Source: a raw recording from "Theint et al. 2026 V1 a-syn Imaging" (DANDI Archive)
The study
Lewy body dementias involve alpha-synuclein aggregates in cortical neurons and impaired visual perception. The authors injected V1 of Thy1-jRGECO1a mice with alpha-synuclein pre-formed fibrils, which seed aggregates, or a control solution, then imaged the awake mice through a cranial window over the following months.

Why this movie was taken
It is one of many recordings collected to compare spontaneous and visually evoked activity. Here the head-fixed mouse faces a black screen, 2 months after injection; the file does not say which injection it received. The upper layers of V1 are imaged. jRGECO1a is a red calcium indicator that brightens in neurons and their processes when they fire; it does not report aggregates. Left: fluorescence. Right: dF/F over each pixel's 30th percentile, black 0% to white +60%; faint flickering grain is photon noise. Pixels are 1.1 µm. The clip covers 59.6 s of a longer session, 150 frames 0.4 s apart, each averaging 4 raw frames (10 Hz), so brief events are blunted. Frames are rigidly aligned and smoothed; motion in depth remains, and bleaching is uncorrected.

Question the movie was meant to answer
Without visual stimulation, which cells or processes in this field change calcium signal, if any, how often, and how strongly?

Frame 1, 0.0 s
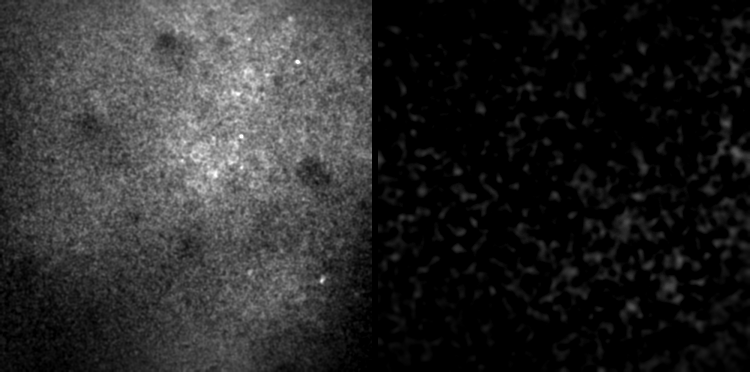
The upper layers of V1 in this awake mouse are a dense mesh of dendrites and axons with scattered cell bodies. Thy1 lines express mainly in excitatory pyramidal neurons, so most of the signal probably comes from their somata and processes, including apical dendrites rising from deeper cells. When such a neuron fires, voltage-gated channels admit calcium and jRGECO1a binds it and brightens within tens of milliseconds. It then dims fast: in V1 of Thy1-jRGECO1a lines the half-decay is about 110-180 ms (PMC6181368), so a brief burst should fade within one or two of these frames. With only a black screen to see, firing should reflect recurrent cortical input and internal state rather than visual drive. Alpha-synuclein seeds could alter that ongoing activity, but this animal's injection is unknown.

At this moment the network is quiet: dF/F holds only faint, scattered grain, somewhat denser to one side, with no cell body or process clearly above baseline. The resting indicator fills the neuropil as a diffuse haze, brightest in a central patch where ring-like profiles about 10 µm across are probably somata with dim nuclei. Dark gaps are probably blood vessels, which lack indicator. The few bright puncta have no matching dF/F signal; jRGECO1a is known to accumulate in lysosomes in these lines (PMC6181368), and they cannot be read as synuclein aggregates.

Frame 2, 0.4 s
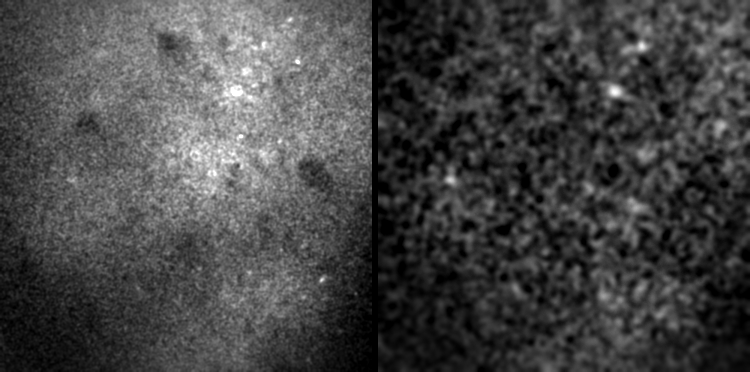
The V1 neuropil brightens almost everywhere within 0.4 s, while the tissue holds still. Overall fluorescence rises by about 16%, in all parts of the field rather than in a few cells. A synchronous barrage of input to many dendrites and axons could do this: in mouse V1, neuropil calcium fluctuates coherently over at least 200 µm (PMC5519560), far more so than neighbouring cell bodies. The fine pattern of somata, puncta and vessels matches before and after, so a shift in depth is not needed to explain the rise; single puncta flicker because each frame collects few photons.

The dark vessels brighten about as much as the tissue around them. They contain no indicator, so much of this light must come from glowing processes above, below and beside them, and the rise cannot be assigned to this focal plane alone. What triggered it is not visible; movement or arousal is a guess, and in darkness running changes pyramidal baseline firing little on average (PMC5946730).

The strongest compact spot lies in the upper central patch, over a ring-shaped profile that is probably a soma. It and two weaker spots may be cells firing on top of the shared rise.

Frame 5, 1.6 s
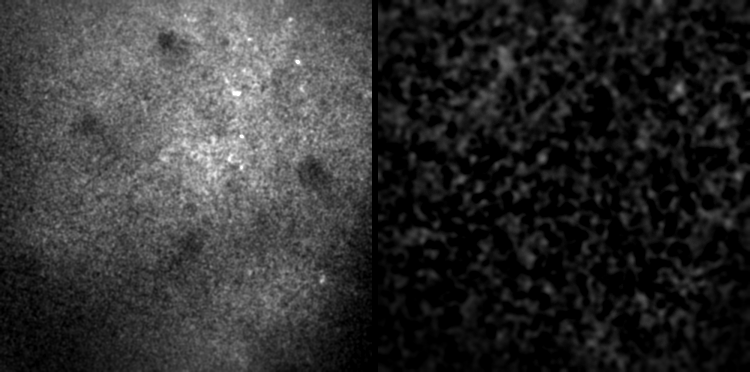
The neuropil's rise proved brief, as expected of a short volley of input and spiking. It peaked at 0.8 s, about twice as strongly in the upper field as in the lower, and was nearly back to baseline by 1.6 s. With a half-decay well under half a second for this indicator in Thy1 mice (PMC6181368), a fall within 0.8 s is ordinary calcium clearance. The uneven spread argues against a simple flicker of the light source, and the fine structure of the tissue stays in register, so movement in depth is not needed either.

Several compact structures fired within the volley. One beside the upper dark gap rose by about 40% over its surroundings at 0.8 s, was weaker at 1.2 s and gone by 1.6 s. A second in the upper patch followed the same course, and a ring-shaped central soma brightened more modestly. A small spot toward the side peaked at 1.2 s and was dimming in place at 1.6 s. Their fading in place is the course expected of calcium, so the earlier volley probably recruited a few cells as well as the shared neuropil.

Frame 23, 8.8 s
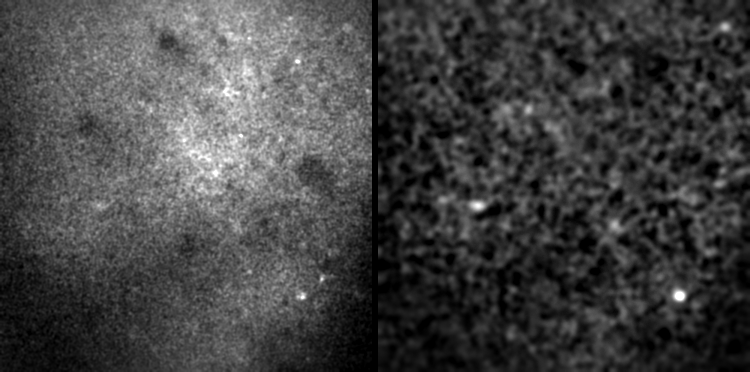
Individual neurons fire against a mostly quiet background, in two separate episodes. Around 4.0 to 5.2 s a few upper structures light up. One near the top edge is bright at 4.4 and 4.8 s and leaves a trace at 5.2 s. Another, toward the side, strengthens from about 30% at 4.4 s to nearly 70% above its surroundings at 4.8 s and is then gone. Both are about 10 µm wide, the size of the ring-like cell bodies here, so they are probably pyramidal somata. dF/F is lowest around 6 s, and the lower neuropil brightens briefly at 6.8 s.

The second episode starts at 8.4 s, when a compact structure beside the steady lower punctum rises by about 50% while the surrounding haze is still weak. It strengthens to over 60% at 8.8 s as the neuropil rises by about 11% across the whole field. Spikes opening calcium channels in a small soma could produce this local jump, and because it precedes the broad rise it is not simply part of it. A second, elongated spot farther across the tissue appears only at 8.8 s. The steady punctum and the vessels keep their places, so these signals look like calcium rather than tissue passing through focus.

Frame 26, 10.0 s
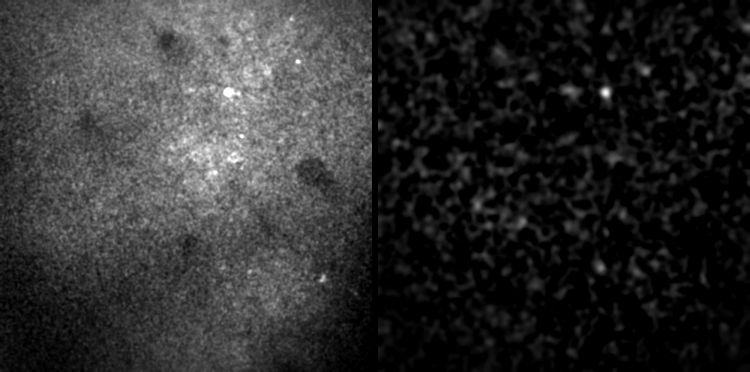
The shared neuropil signal subsides over this interval while different cells take turns firing. The haze falls steadily from 8.8 s and is back at baseline by 10.0 s.

The lower structure goes dark by 9.2 s. Such a fast end suits calcium here: with a half-decay of 110-180 ms in Thy1-jRGECO1a mice (PMC6181368), most of a transient is lost in one 0.4 s step. As it ends, another structure some 20 µm away lights up by about 50% at 9.2 s and is weaker in place at 9.6 s, a visible tail. The elongated spot also vanishes.

An upper central structure goes the other way: it brightens at 9.2 s, again at 9.6 s and further at 10.0 s, in place, while the surrounding haze dims. As the indicator clears so quickly, a growing signal means continued spiking, probably in one of the cluster of somata there. A weaker patch beside it is brightest at 9.6 s and already fading. The tissue itself stays in register throughout.

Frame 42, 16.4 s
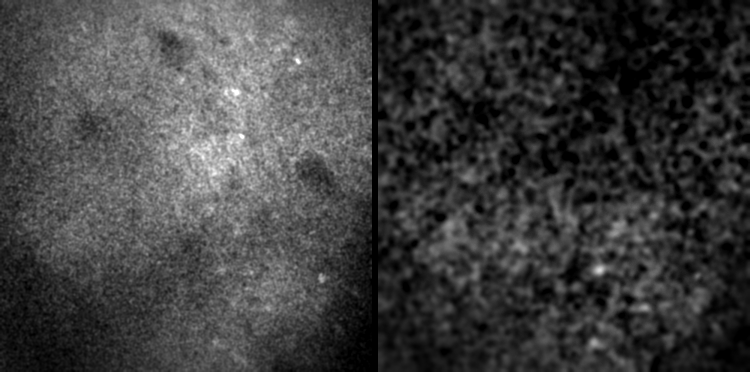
Several pyramidal neurons fire in turn, some for a single burst and one repeatedly. The upper central structure drops sharply at 10.4 s, recovers to about 40% at 11.2 s, holds until 12.0 s and is back at baseline by 12.8 s. With calcium cleared in a few hundred milliseconds, this is at least two bouts of spiking, not one slow decay.

The strongest signal of the interval comes from a neighbouring upper cell, which rises by about 50% at 10.4 s and keeps a weak trace to 11.6 s. A third, toward the upper side, strengthens from 10.4 to 10.8 s and leaves a tail at 11.2 s.

Beside the upper dark gap, one structure peaks at 13.2 s and another, about 15-20 µm away, is active at 14.4 s. They are two neighbouring cells rather than one that moved, since both lie over separate resting profiles. A small lower spot, faint at 10.0 and 15.2 s, brightens in the same place at 16.4 s, perhaps a recurrently active process or small soma; another lower structure fires at 16.0 s.

After a near-silent 15.2 s, the neuropil rises by 16.4 s, roughly three times more in the lower field than in the upper. Fine detail is slightly less crisp at 16.4 s, so a small movement may contribute there, but the regional pattern suggests local shared input.

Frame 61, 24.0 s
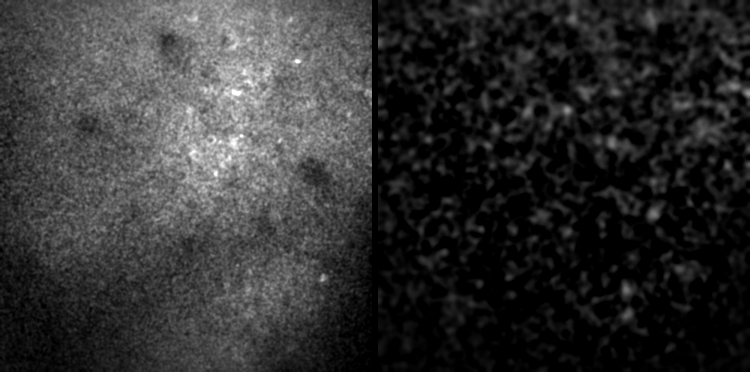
Several neurons fire in overlapping bouts, giving clear evidence of real spontaneous activity. At 16.8 s a structure at the side edge, below the level of the side vessel, roughly doubles in brightness over its surroundings and is still strong at 17.2 s, the largest signal so far. Spots near the upper gap and in the lower field join it while the neuropil is raised; the structure near the lower punctum that fired at 9.2 s is active again.

A compact central soma brightens at 17.6 and 18.0 s, weakens by 18.4 s, then fires more strongly and stays active from 19.2 to 20.0 s, in place and with a visible resting profile. A second structure, higher up, jumps by nearly 50% at 20.0 s and is weaker at 20.4 s. At the same moment a ring-shaped central soma rises by about 20-25%, then stays weakly raised on and off until about 24 s, which keeps its outline visible. Shared recurrent input might recruit these cells together.

In the lower field another soma-sized structure fires at 20.4 to 20.8 s and again, more strongly, at 23.2 to 23.6 s, and others follow at 21.2 and 22.0 s. Activity has therefore moved toward the lower field, where the neuropil also stays somewhat brighter. By 24.0 s only weak scattered spots remain.

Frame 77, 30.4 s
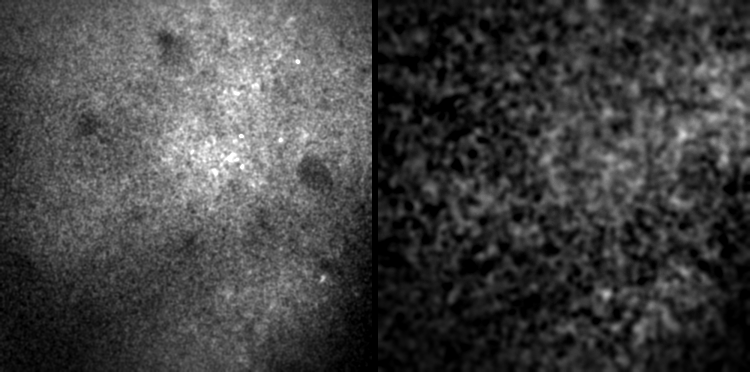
Neurons brighten one after another rather than together, and a broader neuropil rise follows. Two spots near the upper dark gap, about 30 µm apart, are bright together at 25.2 s and gone by 25.6 s. One of them had already risen at 24.8 s, and had fired at 16.8 s too.

A strong signal comes at 27.2 s from a compact structure cut by the field's upper edge. It stays bright at 27.6 s, is faint at 28.0 s and gone by 28.4 s, the course of a short burst followed by clearance, though its position at the border limits confidence.

At 28.4 s a structure just below the upper gap and a sharp one beside the steady lower punctum light up. The latter occupies the place of the structure that fired at 8.4 to 8.8 s, so it is probably the same neuron firing again. It fades to a trace within 0.4 s, which the fast indicator allows.

dF/F nearly vanishes at 29.2 s and rises by 30.4 s, up to about 15% in the upper field toward the side and less elsewhere. The vessels brighten about as much as the tissue around them, so much of the light comes from neuropil outside the focal plane. The fine structure stays in register, so shared input is a better explanation than movement.

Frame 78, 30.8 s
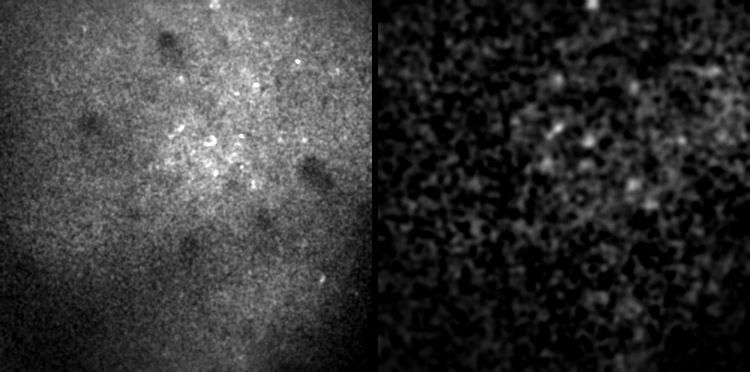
The broad neuropil signal ends and several cell bodies fire at nearly the same moment. The haze loses more than half of its rise in 0.4 s, which is quick but possible, as jRGECO1a in Thy1 mice halves in 110-180 ms (PMC6181368). The tissue has not moved detectably: the central structures match those of the previous frame at least as well as usual, and the side vessel's outline differs no more than photon noise allows.

About eight compact structures stand out together, mostly in and around the central patch. One is a ring-shaped soma, about 10 µm across with a dim nucleus, that rises by about 35% over its surroundings. A short elongated signal beside the central patch is similarly strong and could be a soma or a stretch of dendrite. The structure at the upper edge brightens again where it did at 27.2 s, so it is probably firing repeatedly.

Such near-coincident firing at the end of a neuropil rise fits shared excitatory input reaching several neurons, but one frame cannot show whether they were truly synchronous.

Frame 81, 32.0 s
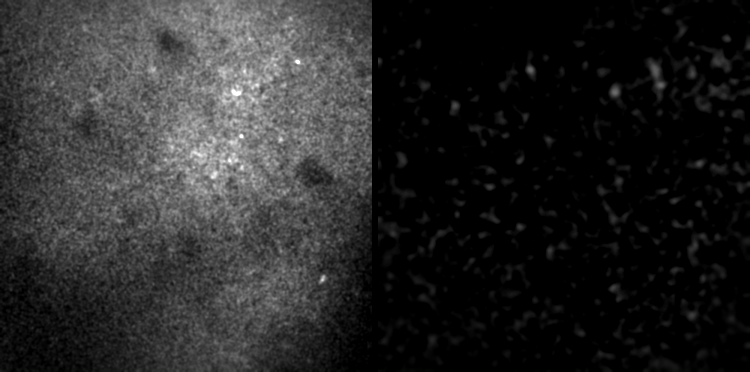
The cells that lit up together at 30.8 s fall quiet as calcium is cleared, and a few others fire. The ring-shaped central soma gives the best example: about 35% above its surroundings at 30.8 s, about 20% at 31.2 s and under 10% at 31.6 s. Its outline fades along with the calcium, as expected when the bright ring is the cytoplasm of the active cell. Most of the others, including the one at the upper edge, fade by 31.2 s.

Three structures then stand out. One just below the upper dark gap, active at 28.4 s, brightens to about 35% at 31.2 s and is gone by 31.6 s. The one beside the steady lower punctum, in the place that fired at 8.4 to 8.8 and 28.4 s, returns more weakly at 31.2 s and dims at 31.6 s. A third, toward the upper side, peaks at 31.6 s and leaves a weak trace.

By 32.0 s the field is nearly silent. The haze drops by about a tenth in this last step, the largest single fall so far. The central structures stay in register, so this is a quiet state rather than a different focal plane.

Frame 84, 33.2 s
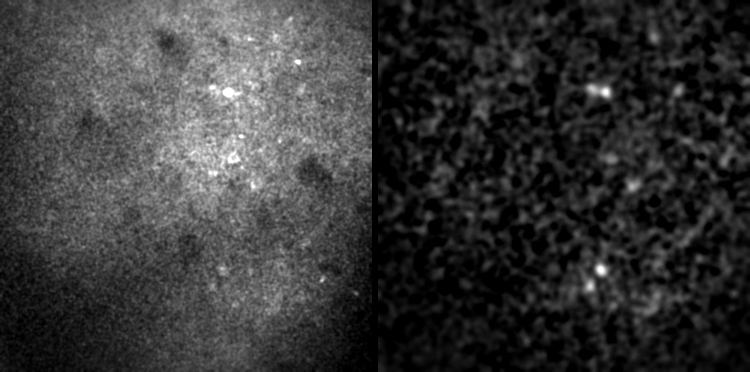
A few neighbouring neurons start to fire after the silence of 32.0 s, on a weak, brief neuropil rise. The haze recovers slightly at 32.4 s, falls back at 32.8 s and rises by only about 5% over baseline at 33.2 s.

In the upper central patch a weak streak at 32.8 s becomes a brighter pair of spots at 33.2 s, about 15 µm apart. That spacing and the two resting profiles beneath suggest two adjacent cell bodies loading calcium, one of them the structure that fired at 9.6 to 12.0 s. In the central patch a ring-shaped soma is raised by about 20-30% from 32.4 s onward, which makes its outline stand out; sustained low-rate spiking would do this.

Two compact lower structures, about 20 µm apart, jump by roughly 40-55% at 33.2 s. One lies where the recurrent lower spot brightened at 15.2 and 16.4 s. A weaker structure just below the central ring also begins to rise. The tissue stays in register, so these changes look like firing. A faint oblique line below the side vessel could be an active process, but it is too weak to judge.

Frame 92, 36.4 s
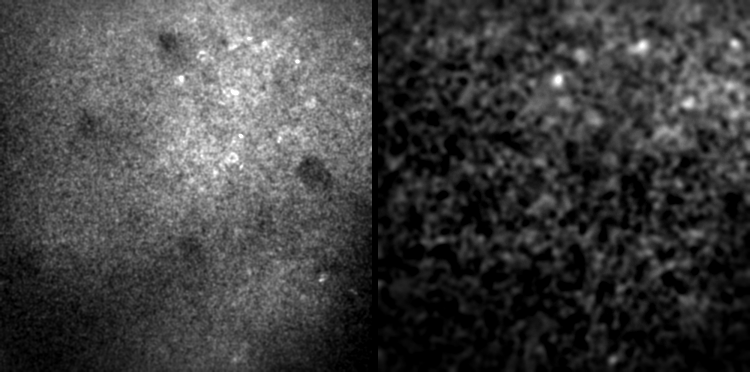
One bout of firing ends and, after a pause, a second builds in the upper field. At 33.6 s the two members of the upper central pair part company: one rises to about 50% and the other has dimmed, so they are separate neurons. The stronger one keeps a trace at 34.0 s. A structure just below the central ring is weak at 33.2 s, nearly 50% up at 33.6 s and gone by 34.0 s, a simple burst. The central ring itself loses its extra calcium by about 34.8 s.

The network is quiet from 34.0 to 34.8 s. At 35.6 s an upper central cell fires by about 50%. At the same time a ring-like structure beside the upper dark gap, probably the soma that fired at 13.2 s, begins to brighten; it peaks at 36.0 s and is much weaker at 36.4 s, as clearance predicts.

At 36.4 s other structures join, the strongest just below the upper gap, while the neuropil rises by about 15% in the upper field toward the side and by only about 6% in the lower field. The central ring reappears with about 20% more signal than its surroundings, so it is probably active again. The regional pattern and stable tissue favour shared input to the upper field.

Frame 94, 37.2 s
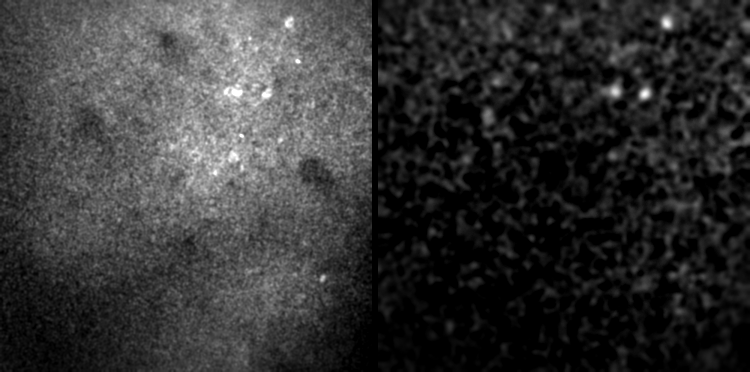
The broad neuropil signal subsides while three cell bodies brighten, so local firing and the shared signal do not simply follow each other. A neighbouring pair in the upper central patch and a third structure nearer the top edge are weak at 36.8 s, then clearly stronger in the same places at 37.2 s, two of them by about 40-45%. One of the pair had already fired at 35.6 s. Because the indicator clears within a few hundred milliseconds, a growing signal means these cells are still spiking. Their bright, ring-like profiles are what calcium filling the cytoplasm around a dim nucleus should look like.

Earlier signals end at different rates. The strongest spot of 36.4 s keeps only a trace at 36.8 s, whereas one farther to the side is nearly as bright at 36.8 s and vanishes by 37.2 s, so it probably fired for longer. The ring-shaped central soma remains about 20-30% up through this interval.

The positions of somata and vessels do not change, so the different time courses are more likely separate spike trains than effects of focus.

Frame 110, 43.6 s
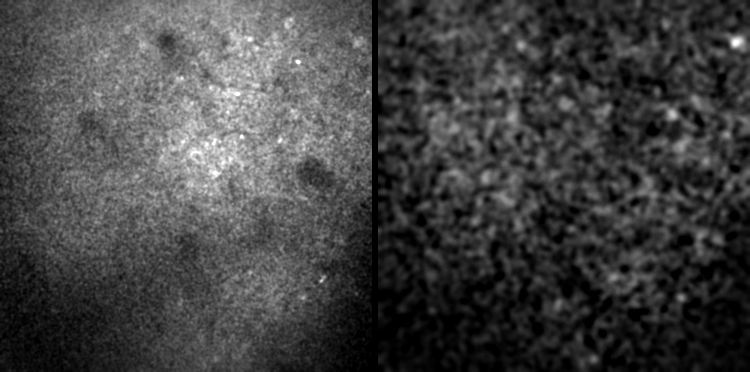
Single neurons keep firing while the network otherwise falls almost silent, then the neuropil brightens broadly again at 43.6 s. Two of the three structures of 37.2 s are without signal by 38.0 s and the third only flickers weakly. A small ring-like structure above the side vessel, probably a soma, becomes the best example: it is up by about 55% at 38.0 and 38.4 s, weaker at 38.8 s, about 30% at 39.2 and 39.6 s and back at baseline by 40.0 s. This is far longer than one transient, so it fired repeatedly for well over a second. A ring-shaped lower structure, beside the steady punctum but distinct from the one active at 8.4 and 28.4 s, fires once at 38.0 s.

From 40.0 to about 42.0 s the central ring is active, 20-40% above its surroundings while dF/F elsewhere is near its floor. Its sharp outline then is a sign of calcium, and it disappears when that calcium is cleared.

Near the upper side edge a structure rises from about 42.8 s to a peak at 43.6 s. In that last step the neuropil jumps by about 12% across the whole field. The vessels brighten with it, so much of the light comes from outside this plane, and the tissue stays in register.

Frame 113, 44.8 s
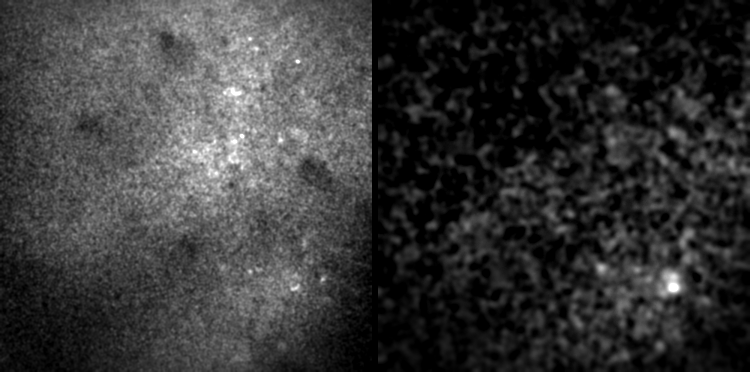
Several neurons fire as the broad neuropil signal reaches its end. The haze stays high from 43.6 to 44.4 s, then collapses in the upper field at 44.8 s while remaining about 12% up in the lower field toward the side, so the shared activity ends regionally rather than everywhere.

The structure near the upper side edge dims at 44.0 s and is almost gone by 44.4 s. At 44.4 s three compact structures in the upper and central patch light up together; one is the ring-shaped central soma that was active from 40 to 42 s. A row of spots above the side vessel rises too, perhaps a beaded process. Most have lost their signal by 44.8 s, a fall that the fast indicator allows (PMC6181368).

A ring-shaped structure beside the steady lower punctum instead strengthens from 44.4 to 44.8 s, reaching about 55-65%, as repeated spikes loading calcium would predict. Its crescent is part of a ring of cell-body size. It matches the cell that fired at 38.0 s, and lies roughly 10 µm or more from the structure active at 8.4, 28.4 and 31.2 s, so the two are probably neighbouring neurons.

Somata and vessels hold their places, so the sudden fall in the upper field need not be movement.

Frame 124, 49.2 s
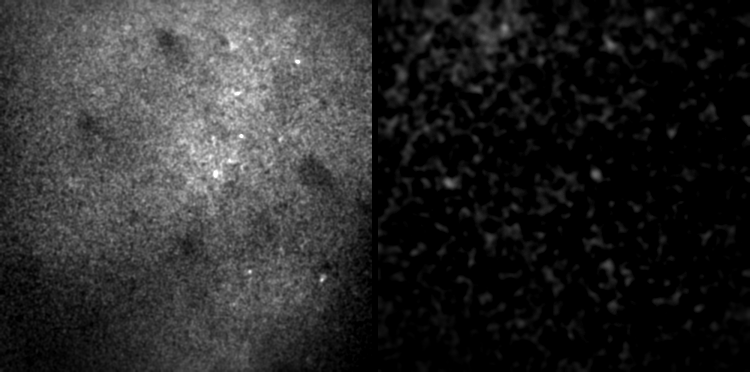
Individual neurons fire sparsely while the shared neuropil signal dies away. The clearest example lies just below the upper dark gap, a structure about 12 µm wide that also fired at 31.2 and 36.4 s. It is bright at 45.6 s, stays bright in place through 47.2 s, dims at 47.6 s and 48.4 s and has no clear dF/F by 49.2 s. As the indicator halves in under 0.2 s in Thy1 mice (PMC6181368), a course of about 3 s cannot be one decay; it means repeated spiking, probably in a soma.

A second structure, near the lower side edge, jumps by about 60% at 46.4 s, stays above baseline through 47.6 s and is gone by 48.0 s. A lower structure fires briefly at 48.0 to 48.4 s. Their different time courses suggest separate activity rather than one synchronous burst.

The ring-shaped structure beside the lower punctum fades over 45.2 and 45.6 s as calcium is cleared. By 49.2 s the network is nearly silent, but a central soma in the place that fired at 17.6 to 20.0 s is starting to brighten again, about 20% above its surroundings.

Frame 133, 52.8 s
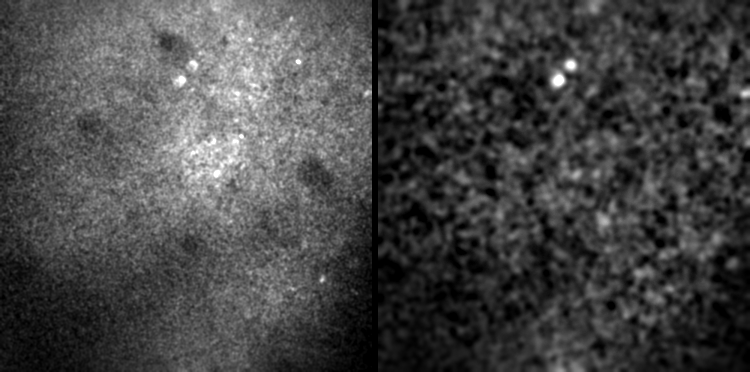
A central neuron that fired earlier fires again, then a broader bout begins with two conspicuous neighbours. The central soma active from 17.6 to 20.0 s, weak at 49.2 s, becomes strong in place at 49.6 s while the rest of the field is nearly silent. It stays up at 50.0 s, dips at 50.4 s, flickers weakly to 51.2 s, and fires once more at 52.4 s. It is therefore one of the most repeatedly active cells in view.

At 52.0 s two upper structures brighten by about 40% and a ring-shaped central soma, the one of 30.8 s, by about 35%. All three are weaker at 52.4 s and nearly gone by 52.8 s, so the ring fades as its calcium clears.

At 52.4 s a close pair lights up beside and below the upper dark gap, by about 60% and 40%, and stays bright at 52.8 s. They are two cell bodies about 23 µm apart; the stronger is the cell that fired from 45.6 to 48.4 s, and neither belongs to the pair of 25.2 s. Their firing precedes the main neuropil rise, which reaches about 12% across the whole field only at 52.8 s. The vessels brighten with the tissue and the structure stays in register, so shared input, partly from outside this plane, is the likelier cause.

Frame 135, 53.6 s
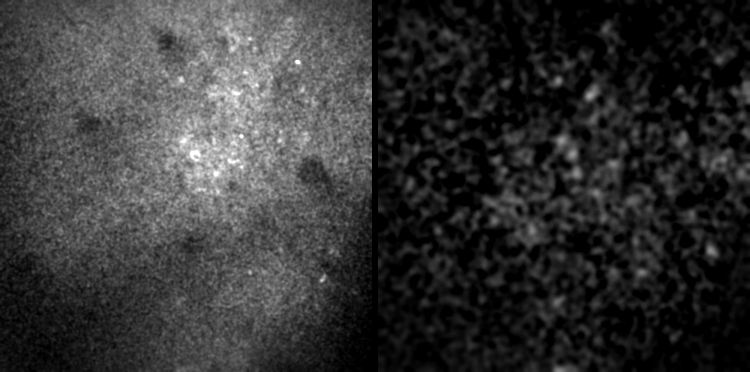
The upper pair stops firing and its calcium is cleared, while the shared neuropil signal lasts slightly longer. Both members drop sharply by 53.2 s, leaving weak dF/F in place, and one still shows a trace at 53.6 s. With a half-decay of 110-180 ms in Thy1-jRGECO1a mice (PMC6181368), a steep fall with a short tail is the expected end of a burst. The somata and vessels hold their places, so movement out of focus is not needed, and the two neighbours were probably active together, whether by shared input or chance.

An upper central structure is faint at 52.8 s, brightens to nearly 40% at 53.2 s and is weaker in place at 53.6 s. It lies on or next to the cell that fired at 33.6 s, so it may be the same neuron.

The broad neuropil signal stays at its peak at 53.2 s, then falls by 53.6 s, most clearly in the upper field. The ring-shaped central soma that was weakly active around 20 to 24 s stands out again at 53.6 s with about 20-25% more signal than its surroundings, so it is probably modestly active rather than returning to focus.

